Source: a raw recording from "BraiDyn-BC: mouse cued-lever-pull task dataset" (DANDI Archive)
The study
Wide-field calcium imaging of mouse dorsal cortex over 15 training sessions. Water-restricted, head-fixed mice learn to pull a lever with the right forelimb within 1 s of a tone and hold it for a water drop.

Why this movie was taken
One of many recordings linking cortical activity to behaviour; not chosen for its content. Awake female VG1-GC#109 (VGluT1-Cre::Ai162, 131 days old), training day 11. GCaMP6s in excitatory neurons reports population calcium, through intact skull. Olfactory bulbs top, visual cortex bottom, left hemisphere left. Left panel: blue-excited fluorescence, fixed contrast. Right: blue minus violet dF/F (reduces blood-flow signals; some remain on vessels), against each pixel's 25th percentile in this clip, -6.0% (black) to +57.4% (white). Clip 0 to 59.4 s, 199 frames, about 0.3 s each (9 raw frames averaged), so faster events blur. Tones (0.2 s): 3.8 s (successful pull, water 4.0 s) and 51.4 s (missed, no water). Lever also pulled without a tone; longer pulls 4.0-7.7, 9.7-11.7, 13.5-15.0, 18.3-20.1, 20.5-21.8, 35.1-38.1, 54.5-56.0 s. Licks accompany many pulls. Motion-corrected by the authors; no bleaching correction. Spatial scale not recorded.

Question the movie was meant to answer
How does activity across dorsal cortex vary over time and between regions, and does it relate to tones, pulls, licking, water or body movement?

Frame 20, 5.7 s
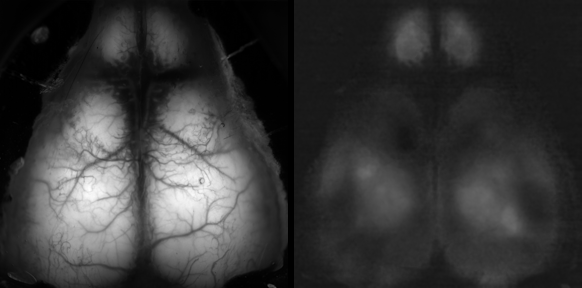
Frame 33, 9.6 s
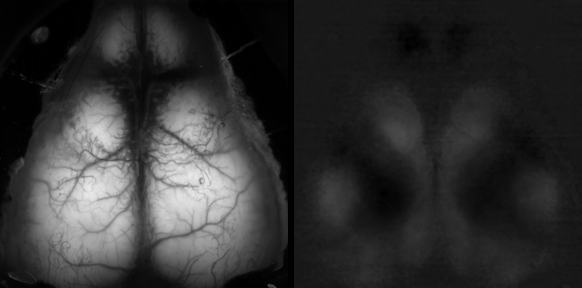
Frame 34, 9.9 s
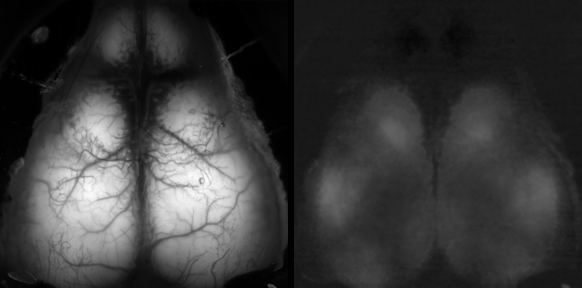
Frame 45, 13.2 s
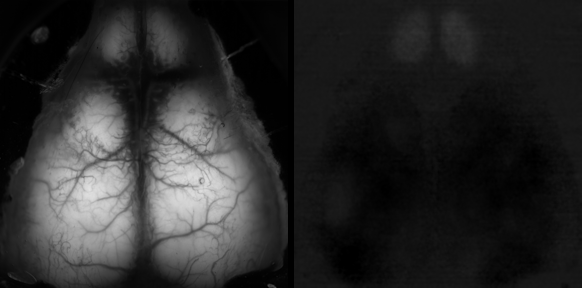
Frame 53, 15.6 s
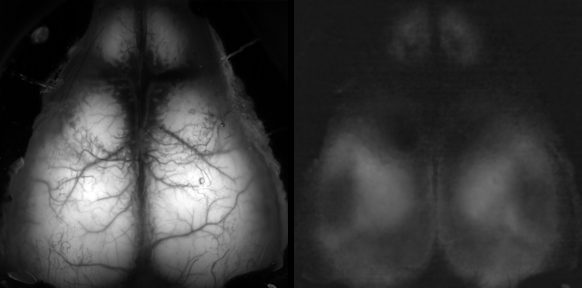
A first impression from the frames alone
Olfactory bulb excitatory signal trails each cortical body-movement wave by about 0.9 s and is darkest in medial frontal states. Seen: the bulbs are at or below baseline while cortex ignites (9.6-9.9, 25.2, 30.6, 46.2, 59.4 s) and bright as cortex falls (11.7, 16.8, 23.1, 38.7, 44.1, 57.6 s). The notes give a lag of about 0.9 s and a correlation of about 0.8 with the central zones, and the raw blue-excited signal changes almost as much as the corrected one. Known: VGluT1 neurons in the bulb include mitral and tufted cells, which respond to sniffing. Inference: a sniffing bout or delayed neuromodulatory drive follows each movement bout. A consistent lag across many uncued bouts is not predicted by the task. A slow blood response remains the main rival.

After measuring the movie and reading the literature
Smell-relay activity trails each cortical movement wave
In awake mice given no odour, the calcium signal of both olfactory bulbs usually rose a few tenths of a second to one second after movement-linked activity in body-sensing cortex (44 of 50 events in four mice, but not clearly in one of them).

Three tests that the interpretation needs could not be run: respiration, pupil, and a GCaMP-free animal. One of four mice also fails the event test. So the timing is the finding; the cause is open.

What is seen: with no odour given, the dorsal olfactory bulbs brighten in repeated waves, after movement-linked activity in the paired central zones of cortex (probably limb and trunk somatosensory areas; location inferred). In a symmetric window the bulb's half-rise is later than the cortical one in 44 of 50 events over six clips, where about 21 are expected by chance. It is 8 of 8 in the main clip (median 0.97 s), 10 of 10 a day earlier in the same mouse, 11 of 14 in GC99 and 10 of 10 in GC52. It is 2 of 3 at rest, and 3 of 5 (no evidence) in GC60. Raw blue light alone gives 41 of 50. In the main clip the correlation rises from 0.56 at zero lag to 0.82 at 0.81 s. The lag differs between clips, 0.38-1.25 s.

Could processing produce it? Frame averaging, display scaling and the percentile baseline act alike on both regions and cannot order them (inference). Blood subtraction is not needed, since raw blue shows the lag. Reconstructed violet is about a tenth of blue in the bulbs of GC109 during the task, but it cannot be recovered in GC52 and GC60, and in GC99 a small opposite-sign violet wave is present. The scattered-light strip is a clean control only in the main clip.

The claim that bulbs are darkest in medial-frontal states holds in GC109 only, and no link remains in the main clip once lagged central activity is removed.

Delay or slowness? Smoothing the cortical trace by about 1 s mimics the trace shape and the half-rise lag of the main clip. It predicts steepest-rise lags of only 0.30-0.45 s, though, against 0.60-0.90 s observed in the four strong clips. A true late onset is therefore favoured but not settled at 0.3 s a frame.

The nearest paper is the source itself, which says that in one session the bulb's pull-aligned activity closely matched pupil dilation, which followed the pull. Arousal input and sniffing are both plausible; sniffing before movement in rats and the lack of effect of a noradrenergic blocker count against simple forms of each. What is left as new is the single-event lag across animals: a modest extension of a pattern the authors mention.

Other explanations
1. Slow blood response: about 7%. Against: large positive swings in raw blue; reconstructed bulb violet SD 0.67-0.69% in main, day 10 and GC99. Not clean: in GC99 that small violet signal is anticorrelated with cortex (-0.67 at 0.93 s), as a delayed absorption change would be, though of wrong sign and small against blue 3.3%; at rest bulb violet follows the corrected bulb (r 0.83; SD 1.24 vs blue 11.0%). Not testable in GC52 and GC60, where dim-pixel damping makes blue minus corrected a copy of blue (slopes 0.47, 0.49). The GFP test cannot be run.
2. Slower calcium kinetics or summation instead of a true delay: about 40%, compatible with the best explanation. For: an exponential without delay fits nearly as well (main 0.78 vs 0.83; day 10 0.79 vs 0.82; GC99 0.80 vs 0.80; GC52 0.80 vs 0.82; rest and GC60 no delay needed, tau 3 s); a 1 s low-pass gives a half-rise lag of 0.96 s in main, equal to the 0.97 s seen. Against: it predicts steepest-rise lags of only 0.30-0.45 s in the four strong clips, observed 0.90, 0.90, 0.90, 0.60 s (main, day 10, GC99, GC52), with frames of 0.3 s.
3. Scattered cortical light, brain movement or focus: about 4%. The strip control fails to exclude it outside main, but scatter cannot exceed its source in delay.
4. Licking, water or task odour: not required at rest. Day 10 records no licks although water was given, so its lick sensor may have failed.
5. Chance: excluded for main, day 10, GC99, GC52; not excluded for GC60 (p 0.44) by events.
6. Medial-frontal inhibition of the bulb: not supported (one mouse only).

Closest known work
Nearest: PMC12307678 (opened, passages; source paper): bulb has a late, pupil-like time course after lever pull in one session. Same preparation and order. Left as new: a measured lag against cortex in single events, uncued pulls and four mice, with its limits.
PMC3610170 (opened, passages): mitral/tufted calcium in awake mice is predicted by sniff timing, each sniff giving a small response in all glomeruli without odour; no neocortex or movement.
PMC7378796 (opened, passages): bulb neurons lock to sniffing without odour.
PMC13116878 (opened, passages): basal glomerular activity depends on brain state and cholinergic input; no movement timing in passages read.
PMC5105162 (opened, passages): noradrenergic and cholinergic axons in cortex precede pupil changes and track walking; not the bulb.
PMC9298976 (opened, passages): rat bulb and motor cortex; sniffing precedes stimulated locomotion, an order that speaks against a simple 'sniffing trails movement'.
PMC10238096, PMC11209646, PMC9671502: only abstract openings seen in search results, not opened.

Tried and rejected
Asymmetric-window event test: biased, replaced by; a check crashed on the few-event rest clip, and its null on the median lag was uninformative (main p 0.048, day 10 p 0.097) because it ignores consistency across events. Medial-frontal suppression: fails in 3 of 4 mice. A fixed 0.9 s delay: varies 0.38-1.25 s. Pure low-pass: fits trace shape, underpredicts steepest-rise lag. Violet in GC52 and GC60: uninformative. Gap-strip control: clean in main only. Saturation: no change in lag. All ten literature searches were used; none turned up this lag quantified, which is weak evidence of absence.

